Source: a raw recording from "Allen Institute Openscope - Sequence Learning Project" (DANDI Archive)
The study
Head-fixed mice on a running wheel passively watch three 2 s greyscale natural movie clips (A, B, C) while multi-plane two-photon microscopy images four visual cortical areas at two depths each. It asks whether cortical neurons come to predict a learned sequence, and whether this is common to several areas.

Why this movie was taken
It is one excerpt of many recordings, not chosen for what it shows. Mouse 683238 (male, 101 days, Cux2-CreERT2;Camk2a-tTA;Ai93) has had one earlier training session; this is the random-order part after 500 A-B-C repeats, 53 min in. Lateromedial visual cortex (LM), 275 µm deep; GCaMP6f in upper-layer excitatory neurons brightens when a cell fires. Left: fluorescence. Right: dF/F against each pixel's median in this clip, 0% (black) to +56% (white). Flickering speckle is noise. 142 frames, about 0.42 s apart, 0 to 59.32 s; 4 raw frames averaged, smoothed; 1.2 µm pixels. Onsets (s): grey -1.2, 0.8, 4.8, 18.8, 24.8, 28.8, 34.8, 38.8, 42.8, 48.8, 52.8, 58.8; A 6.8, 26.8, 30.8, 32.8, 40.8, 46.8; B 2.8, 10.8, 14.8, 16.8, 20.8, 22.8, 44.8, 56.8; C 8.8, 12.8, 36.8, 50.8, 54.8. Running speed is 0 throughout.

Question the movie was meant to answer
Which cells in this field become active, when, and does their activity relate to the clips or grey screen?

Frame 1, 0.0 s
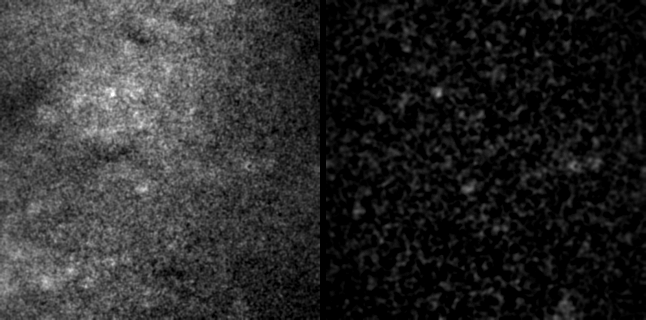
The tissue is LM, a higher visual area that gets much of its input from primary visual cortex. The labelled cells are upper-layer pyramidal neurons, which excite one another locally and project to other cortical areas, while unlabelled interneurons hold their firing down. When a neuron spikes, calcium enters through voltage-gated channels and binds GCaMP6f. In other work this signal rises within about a tenth of a second and decays over several tenths, so single spikes can be missed and bursts should last one to a few frames here. The mouse has just seen 500 A-B-C repeats, and the random order can test whether cells follow a clip's content, its novelty or its expected position. With the animal stationary, running cannot explain changes in activity.

At this moment the screen is grey, 1.2 s after a grey onset, and the population is mostly quiet. Only a few roughly soma-sized spots rise modestly above their own medians: one in the brighter upper tissue, one near the centre, which the close-up shows most clearly, and a fainter pair to the side. These are probably spontaneous firing or calcium left over from earlier activity; one frame cannot separate the two. The diffuse glow is probably neuropil and out-of-focus cells, and the dark gaps probably blood vessels or their shadows.

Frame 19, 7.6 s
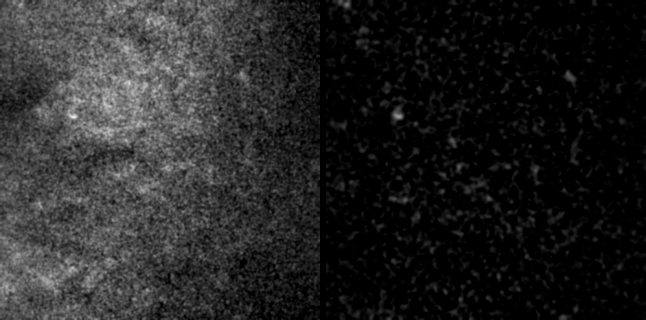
During the grey screen, LM fires sparsely and repeatedly, and the clearest burst comes at 2.1 to 2.5 s, 1.3 to 1.7 s into grey and before clip B. Two adjacent cells right of centre brighten strongly, along with several near the top of the field. One of the pair was already active at 0.8 and 1.3 s and its neighbour at 0.0 s, and a left-edge cell peaked on its own at 1.7 s, so these cells probably fire recurrently during grey rather than just carrying leftover calcium. Anticipation of a clip is possible, but one instance cannot separate it from spontaneous firing.

At 3.8 s, within B, no soma stands out, and the faint field-wide rise could be neuropil input, or a baseline or focus shift. At 4.2 s, 1.4 s into B, a single upper-right cell fires strongly. Its signal then falls by roughly half per frame through 4.6 and 5.0 s, so what remains in early grey is calcium from late B. A lower-right cell active at 5.0 s was silent in B and fires in grey. By 6.3 s the field is nearly silent.

Now, 0.8 s into A, a cell at the edge of the bright tissue fires. More faintly, so does the cell that burst in late B, which argues against strict tuning to a single condition.

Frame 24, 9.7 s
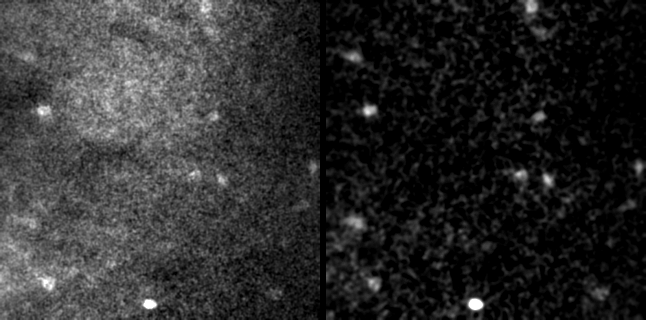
LM passes activity from one small set of pyramidal cells to another as the clip changes from A to C. Late in A, a lower-central cell fires at 8.0 and 8.4 s and has nearly gone by 8.8 s. A cell near the lower-left edge stays active from 8.0 to 8.8 s, while several upper cells are brief. Around C's onset, a cell at the bottom brightens abruptly and stays very bright through 9.7 s, and one at the right edge stays active too. GCaMP6f would have decayed noticeably by then, so the bottom cell probably keeps spiking.

By 9.7 s, about 0.9 s into C, several scattered cells join, including one beside the dark gap on the left and a pair right of centre. Distinct cells at distinct moments fit neurons driven by particular features as each clip unfolds. The bottom cell is the best C candidate, but the 0.4 s sampling blurs its onset, and later C presentations must test it.

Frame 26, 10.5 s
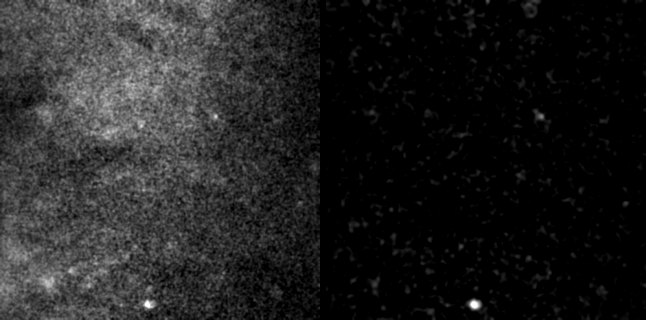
LM's response thins to almost a single neuron as C nears its end, after a brief handover between cells. The pair right of centre and the right-edge cell have largely faded by 10.1 s, and the cell beside the dark gap is weakening. At that moment the lower-left cell peaks, and so does a cell at the right margin of the bright tissue. By 10.5 s the lower-left cell is back near its median and only a trace remains in the other, so each probably fired a short burst whose calcium was then cleared.

The bottom cell outlasts them all. It shrinks and dims but is still strong 1.7 s into C, which supports repeated spiking, probably driven by content that persists through the clip. The field-wide signal also drops, perhaps from less neuropil input or a baseline shift. Spikes that stop, with or without local inhibition, could explain this quiet; the mechanism is not visible. B has not started, so its onset did not cause the silence.

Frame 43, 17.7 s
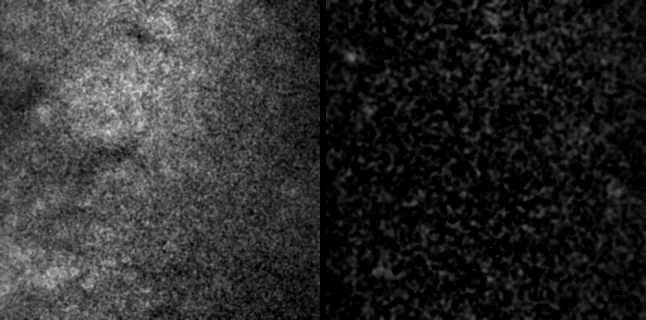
LM's bottom cell does not repeat its sustained C response, which weakens it as the best C candidate. It fades to a trace by 11.8 s in B and stays silent in every frame of the next C, although it was strong 1.7 s into the previous one. Each frame averages about 0.4 s without gaps, so a large burst is unlikely to have been missed. Its first response may have been spontaneous, or have depended on brain state or the preceding clip.

A lower-central cell bursts 1.0 s into B but not at the same phase of the B now playing. The cell beside the dark gap fires in B and again as the second C ends, at 14.7 s, having also fired in the earlier C, so it is not selective for one clip. The upper-left cell looks like a B candidate: clear at 12.2 s, strong 0.3 s into the second B, and faint again now in the third. But it also fired 0.9 s into the first C, at 9.7 s, so it prefers B at most. Such variability is common in upper-layer cortex, where recurrent input and adaptation probably modify visual drive.

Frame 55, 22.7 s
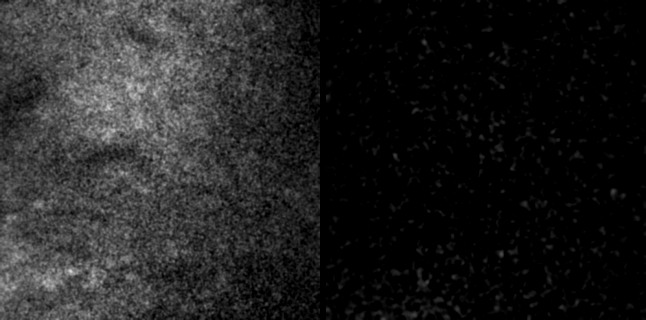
LM becomes most active during grey, in a loosely synchronous burst 1.4 s after grey onset. As B ends, a lower-right cell is active, and it stays active through grey until 0.2 s into the next B, long enough to suggest repeated spiking. At 19.4 s a right-of-centre cell fires and is gone by 20.2 s, when one upper cell flashes strongly and several others join, including one in the far upper-left corner. With the screen blank and the mouse still, recurrent or state-driven excitation is the likely source. The 2.1 s burst came equally late in grey, but LM was nearly silent at 6.3 s, so expectation of a clip remains unproven.

The cell beside the dark gap fires within grey, peaking at 20.6 s and already declining 0.2 s into B, so B neither started nor strengthened its burst. The upper-left B candidate weakens: it is faint in grey and absent from this B. A lower-left cell fires 1.1 s into B, then quiet follows by 22.7 s; the field-wide drop could also be a baseline or focus shift.

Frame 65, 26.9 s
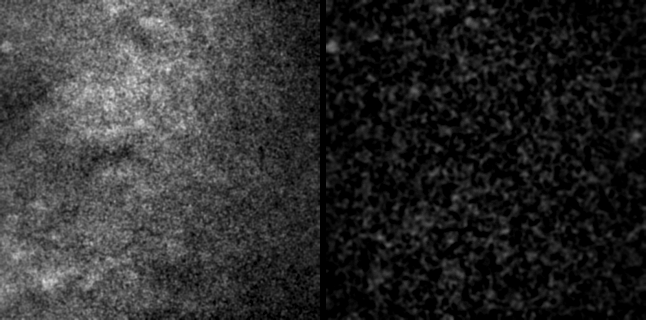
LM again fires most strongly during grey, after passing through the repeated B with only brief, isolated bursts. A lower-central cell responds faintly 0.8 s into B. An upper cell then fires strongly at 24.0 s and is gone by 24.4 s, when a lower-left cell bursts 1.6 s into B. That cell has lost about half its signal by the switch to grey, so late B or chance, not the switch, began its firing.

By 25.7 s, 0.9 s into grey, a cell at the left edge is very bright. It remains strong at 26.1 s and is only a trace at 26.9 s, as expected of a vigorous burst whose calcium is then cleared. A response to the clip's end could have triggered it, but so could recurrent excitation. At 26.1 s a cell in the bright tissue joins it, with weaker cells to the right and lower left.

Three of the four grey periods now show mid-to-late activity, but involving different prominent cells, which favours variable internal drive over a fixed grey response. A began only 0.1 s ago, too recently to judge its effect.

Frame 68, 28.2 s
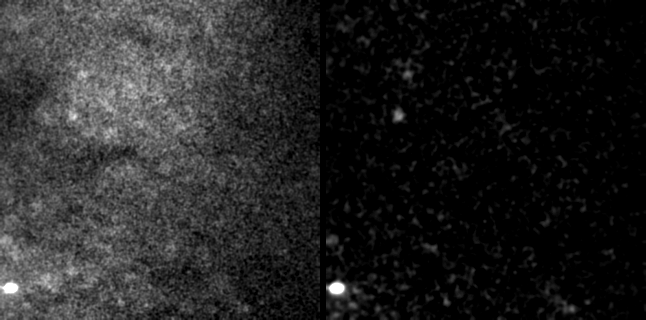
LM answers this A with a few brief, isolated bursts, then with one exceptionally strong one late in the clip. A cell in the lower-left corner, inconspicuous at 27.8 s, saturates the dF/F scale at 28.2 s, 1.4 s into A. Its sharp rise in a compact, roughly soma-sized spot, with neighbouring tissue steady, fits a dense burst of spikes flooding the cell with calcium. It is the same cell that became active 1.2 s into the first A, so a feature at that phase of A may drive it, although the earlier response was weaker.

A cell at the left of the bright tissue is faintly active at 27.3 s and stronger at 28.2 s, probably firing twice. It also fired 0.8 s into the first A, which makes it a second, weaker A candidate. A right-of-centre cell appears only at 27.8 s. The left-edge cell that burst in grey has cleared its remaining calcium. The field-wide signal falls, so the strong burst is not part of a population-wide surge; less neuropil input or a baseline shift could explain the fall.

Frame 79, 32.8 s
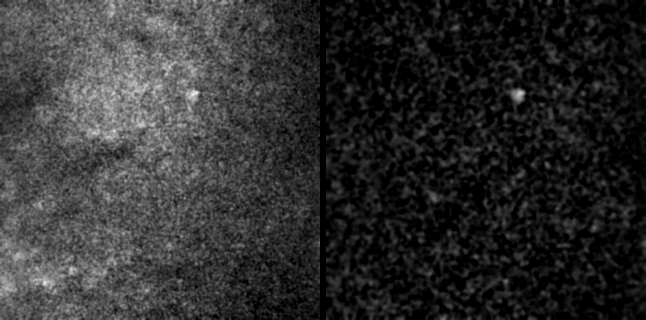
LM's lower-left-corner cell finishes its strong burst well into grey, then fires again as A returns. It is still strong 0.6 s into grey, at 29.4 s, faint at 29.9 s and gone by 30.3 s. Isolated bursts in this field lose about half their signal per frame, so spiking probably continued past the clip, although the very large calcium load could also slow clearance. In the new A, a broad signal at the left edge 0.3 s in may mix this cell with a neighbour, but by 31.6 s, 0.8 s into the clip, the corner cell itself is compact and near saturation. It is roughly halved by 32.0 s and nearly gone by 32.8 s. A third response in three presentations strengthens it as an A candidate, though this one starts earlier and ends sooner.

Late grey is nearly silent at 30.3 s apart from a faint upper cell, which weakens the idea of a regular pre-clip burst. A central cell is weakly active late in A. At 32.8 s a cell at the right margin of the bright tissue fires; the repeated A has only just begun, so late-A content or internal drive is likelier than its onset. The field-wide rise at 31.1 and 32.8 s could be neuropil input or a baseline shift.

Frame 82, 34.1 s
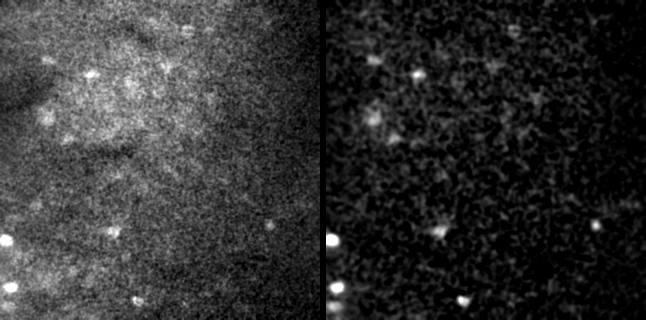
LM moves from near silence to its broadest clip-period burst so far as the repeated A unfolds. The cell at the right margin of the bright tissue is nearly gone 0.4 s into A, so that firing did not persist. By 0.9 s the lower-left-corner cell is at or near saturation while an upper cell flashes. By 1.3 s the upper cell has mostly faded, but the corner cell stays saturated. A second left-edge cell also saturates, and lower-central, bottom, right-side and several upper-left cells join.

The corner cell's fourth response in four presentations makes it the strongest A candidate by far. The left-edge cell was weakly active late in the A that began at 26.8 s, and the bottom cell probably matches one that fired 1.6 s into the first A, so they may follow late-A content too. The lower-central cell lies just below the one that fired in the first A, so it is not a repeat. Shared mid-to-late A content probably recruits some of these cells, with recurrent excitation or brain state setting how many join, since the preceding A drove the corner cell strongly but few others. Strong group activity is therefore not confined to grey, as the earlier bursts had suggested.

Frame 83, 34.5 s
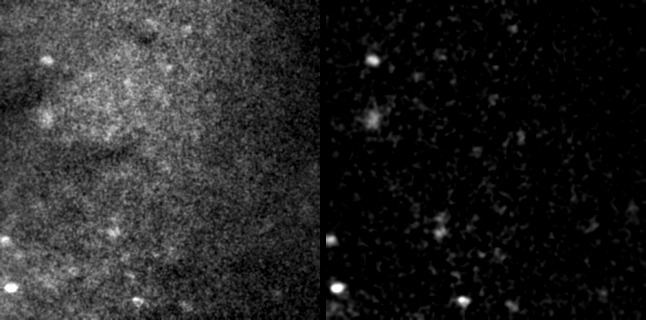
LM's broad burst narrows to a smaller set of cells as A nears its end, 1.7 s in, with cells dropping out at different rates. The lower-left-corner cell remains near saturation and the bottom cell stays strong, so both probably keep spiking, although a large calcium load could prolong the signal. The second left-edge cell dims, the lower-central cell weakens, and the right-side cell and one upper-left cell fall to traces, as expected after short bursts.

The cell above the dark gap instead strengthens as its neighbours fade, so it was probably recruited later or is still firing. This staggered order argues against one shared pulse of excitation and fits cells following different moments of A, though recurrent input could also stagger them. The broader source beside the gap persists, perhaps a slightly out-of-focus soma with its processes.

The bottom cell lies about 15 µm from the former C candidate and is a different neuron, so its firing in late A says nothing about that cell's selectivity. The field-wide fall could be less neuropil input or a baseline shift. Grey has not begun, so clip offset did not cause the narrowing.

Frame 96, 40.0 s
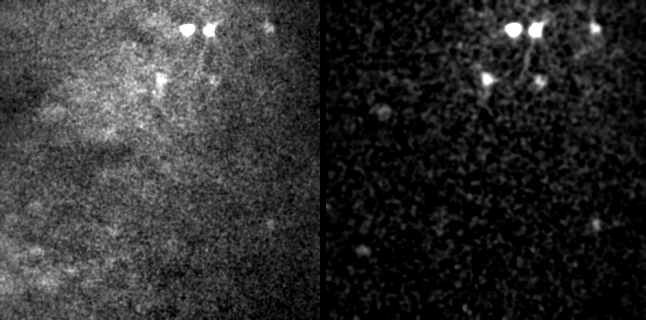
LM shifts from a loose set of cells in one grey period to a compact, intense burst in the next. By 35.3 s, 0.5 s into grey, the corner cell is only a trace and the bottom cell is gone, so their strong firing ended around A's offset. Upper, central, lower-central and right-edge cells are then active; the upper cell stays bright until 0.2 s into C, probably through repeated spiking. At 38.3 s, 1.5 s into C, a lower cell is brightest. The neuron that was the first C candidate stays silent throughout this C, its second failure.

After a lull at 39.1 s, the same upper cell saturates at 39.5 s, 0.7 s into grey. By 40.0 s its neighbour, about 26 µm away, saturates too, with three nearby cells. A thin process lights up from the neighbour, probably a dendrite filled with calcium by back-propagating or dendritic spikes. Surrounding signal rises mainly in the upper half, suggesting local neuropil recruitment, though a focus shift could contribute. Clustered recurrent excitation could spread the burst from the first cell, as could shared input; anticipation of A remains untested.

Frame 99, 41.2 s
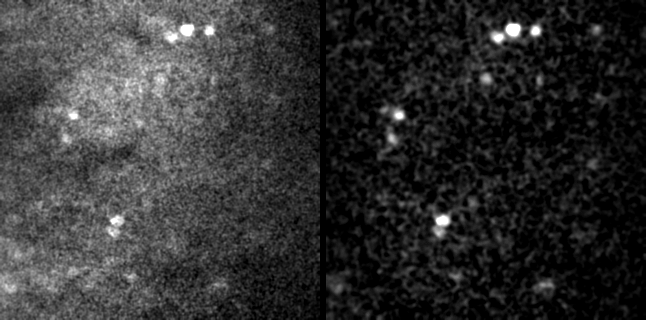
LM hands over from the burst that began in grey to a new set of cells as A starts. The two upper cells stay saturated from 40.0 to 40.8 s, when A begins, so they probably keep spiking, although large calcium loads could prolong the signal. The neighbour's process fades by 40.4 s, as thin dendrites clear calcium faster than somata. The two cells below them sharpen at 40.4 s and fade by 41.2 s, when the neighbour also shrinks.

By 41.2 s, 0.4 s into A, a third cell joins the upper pair and two cells fire at the left side of the bright tissue. One of those two fired 0.8 s into the first A and 0.5 and 1.4 s into the second and in no other condition so far, so A's content may drive it, though it missed the two A presentations before this one. A lower-central cell was already active around the switch, and the cell touching it now fires strongly. The surviving upper cell was not started by A, and its earlier firing across grey into C argues against A-specific anticipation. The lower-left-corner cell shows only a trace, but its strongest A responses came later in the clip.

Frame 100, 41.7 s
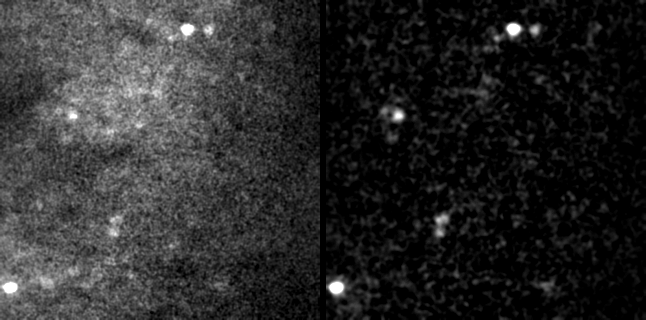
LM's lower-left-corner cell fires its A response again, jumping from a trace to saturation within one sampling step, 0.9 s into the clip. It has now responded in all five A presentations, reaching near-maximal signal between 0.8 and 1.4 s in the last four. It does so whether grey or another A came before, so content in mid A is a likelier driver than sequence position. The smaller first response, and the early, short one in the A that began at 30.8 s, show that strength and duration still vary, probably with recurrent input or brain state.

Most of its predecessors fall silent as it fires, so this is not a population surge. One cell flanking the surviving upper cell drops to a trace and the other dims, while the lower-central cell that had just burst loses much of its signal; its touching partner persists weakly. The central upper cell remains saturated, 1.7 s after it was already so in grey, which favours continued spiking largely independent of A. One cell at the left of the bright tissue also stays active.

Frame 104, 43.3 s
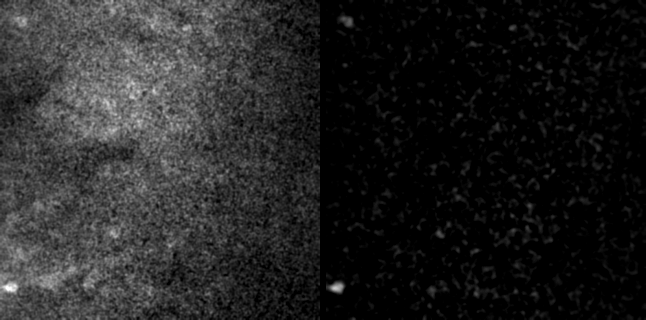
LM's lower-left-corner cell holds its A response through the second half of the clip, then lets go as the screen turns grey. It stays saturated from 41.7 s to 42.9 s, 0.1 s into grey, which suggests sustained spiking, and by 43.3 s is dim and shrunken, as expected when firing stops and calcium is cleared. It also dimmed around the end of the A that began at 32.8 s. But it stayed strong 0.6 s into grey after the A before those and had halved by 1.2 s into the A that began at 30.8 s, so A's content fits the start of its response better than its end.

The central upper cell fades stepwise to a trace by 42.9 s, mostly before A ends, so clip offset did not start its decline. Of the touching lower-central pair, the lower cell strengthens at 42.1 s and then weakens. The left-edge cell that saturated in the previous strong A is briefly active again at 42.1 s, 1.3 s in, which repeats its phase at lower gain and makes it a tentative late-A candidate. A bottom cell at 42.5 and 42.9 s is a different neuron from the one active in that A. Early grey is almost silent, with one weak upper-left cell.

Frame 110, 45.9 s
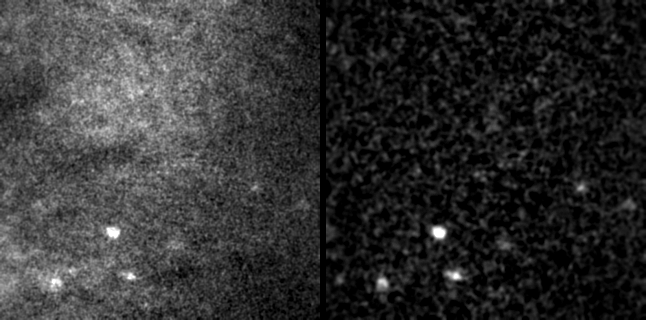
LM moves from sparse grey-period firing to a focused burst among its lower cells as B unfolds. A cell in the far upper-left corner peaks 1.0 s into grey and is nearly gone by 44.6 s. It is not the earlier B candidate, which lies about 40 µm away; it also fired 1.0 to 1.8 s into the grey that began at 18.8 s and in no clip so far, so internal drive in grey probably recruits it. A lower cell fires at 44.6 s, before B, so B did not start it. It dims by 45.4 s and strengthens again at 45.9 s, probably a second burst.

A lower-left cell joins 0.2 s into B and peaks at 0.6 s, when a lower-central cell leaps to saturation and stays there through 1.1 s. Both fired more weakly near this phase of an earlier B, making them B candidates, though those responses varied. Early-to-mid B content probably drives them, with recurrent input setting the gain. The lower-left-corner cell clears its calcium by 43.8 s and shows at most a trace in B, which supports its preference for A.

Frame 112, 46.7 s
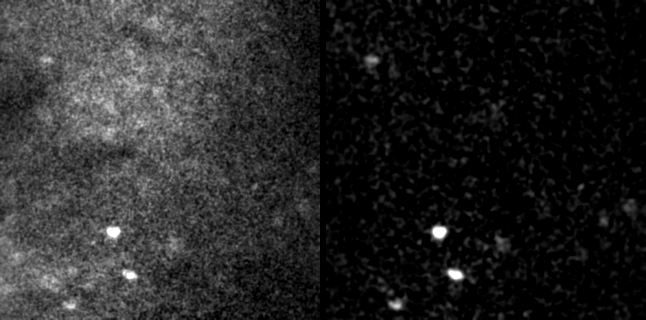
LM sustains a small ensemble through the second half of B, with two lower cells staying strongly active while weaker partners change around them. The lower-central cell remains saturated until 46.7 s, 1.9 s into B. At least 1.3 s of saturation suggests repeated spiking, although a large calcium load could prolong it. Its earlier B responses were brief or faint, so B content alone does not set its duration; recurrent input or brain state probably adds gain.

The lower cell climbs to saturation by 46.3 s and holds there, so its second burst intensifies, but its pre-B firing leaves its tuning open. The lower-left cell fades by 46.3 s and is gone by 46.7 s, while a cell below it emerges and strengthens, consistent with different cells following different moments of B. A cell above the dark gap appears only at 46.7 s, just before A, so A's onset did not trigger it. The field-wide signal falls again, through less neuropil input or a baseline shift, so this is not a general surge.

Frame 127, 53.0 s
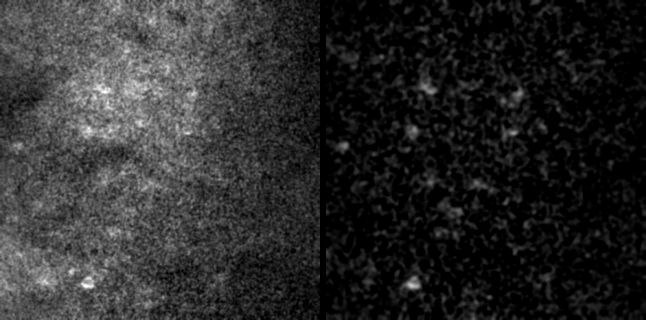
LM's lower-central cell carries strong activity from B well into A, then declines as the population thins. It is still saturated 1.2 s into A, too long after B for calcium decay alone, so it was probably still spiking. A weaker signal lingers through grey with a small second rise at 50.1 s. B may have recruited the cell, but B content cannot explain its full duration; recurrent drive or shared features could. Its lower partner fires again at 47.5 s, then dims.

The lower-left-corner A candidate stays silent through this A, its first failure in six presentations; the lower-left cell moderately active at 48.0 s is a different one, about 40 µm away. This is also the first A to follow B directly, but one instance cannot separate context from ordinary variability. A cell at the right margin of the bright tissue fires at the A-to-grey switch. It lies about 20 µm from the cell that fired at 32.8 s and fired at a C onset before, so it does not support late-A tuning.

C evokes little, with near silence at 52.2 s. By 53.0 s, 0.2 s into grey, scattered cells are weakly active, led by a lower-left cell faintly active at C's start. Several were already active at 52.6 s, so late-C content or internal drive, rather than clip offset, began this; a focus shift may exaggerate the broader rise.

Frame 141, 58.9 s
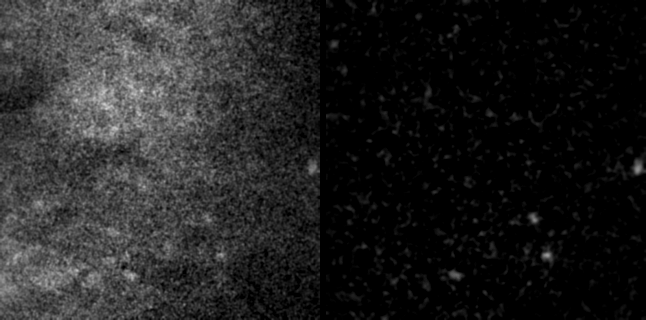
LM quietens early in grey, then recruits small groups of cells before C and through C and B. The scattered firing at 53.0 s is gone 1.1 s into grey, leaving one right-edge cell. At 54.7 s, as grey ends, an upper cell and three upper-left cells fire together, and two of them persist into C. Their activity starts at or just before C's onset, within one 0.4 s frame, too early for C's content to explain easily. The upper cell and the far upper-left cell both burst in earlier grey periods, so internal drive is likelier than anticipation, which stays possible.

By 1.2 s into C a right-of-centre cell fires strongly, and a thin process, probably its dendrite, carries calcium too. It is gone by 56.8 s, as expected of a short burst. At that C-to-B switch, a cell at the lower border of the bright tissue fires strongly, as it did weakly around the end of the previous C. Late-C content is plausible, but it was silent at the end of the first three.

In B, a lower-right cell fires 1.3 s in and persists into grey; it is not the lower-right cell that spanned B's end at 18.8 s. At 58.5 s the lower cell that fired strongly in the preceding B bursts again, 1.7 s in. It also gave weak signals 1.5 to 1.7 s into four earlier B presentations, so it is the better late-B candidate, although it has fired in C and grey too. The lower-left-corner cell's mid-A response remains the best-supported clip relationship.

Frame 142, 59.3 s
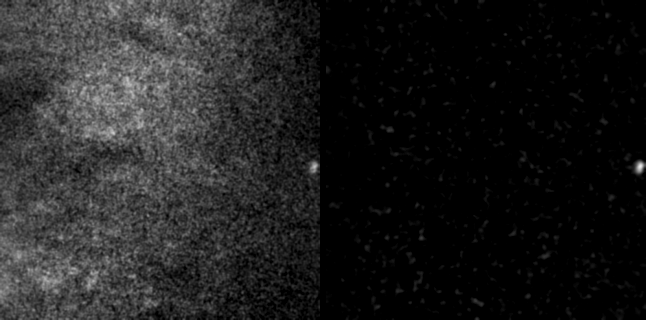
LM narrows to a single strongly active neuron as the grey screen settles in. The two lower-right cells and the lower-central cell, still active 0.1 s after B ended, are indistinguishable from background by 0.5 s, as expected when firing stops and GCaMP6f's calcium is cleared. Firing that began in late B therefore did not outlast the clip by more than a few tenths of a second.

The right-edge cell instead brightens into a compact, soma-sized spot while its surroundings stay dark, so it is probably still spiking, with no sign of a population surge. It was already active at 58.9 s, 0.1 s into grey, so the switch may not have started it. The same cell fired around the first C's onset, late in the grey that began at 42.8 s and in the last grey period, so internal or recurrent drive is likelier than tuning to one clip. The clip ends before late grey, leaving anticipation untested here.

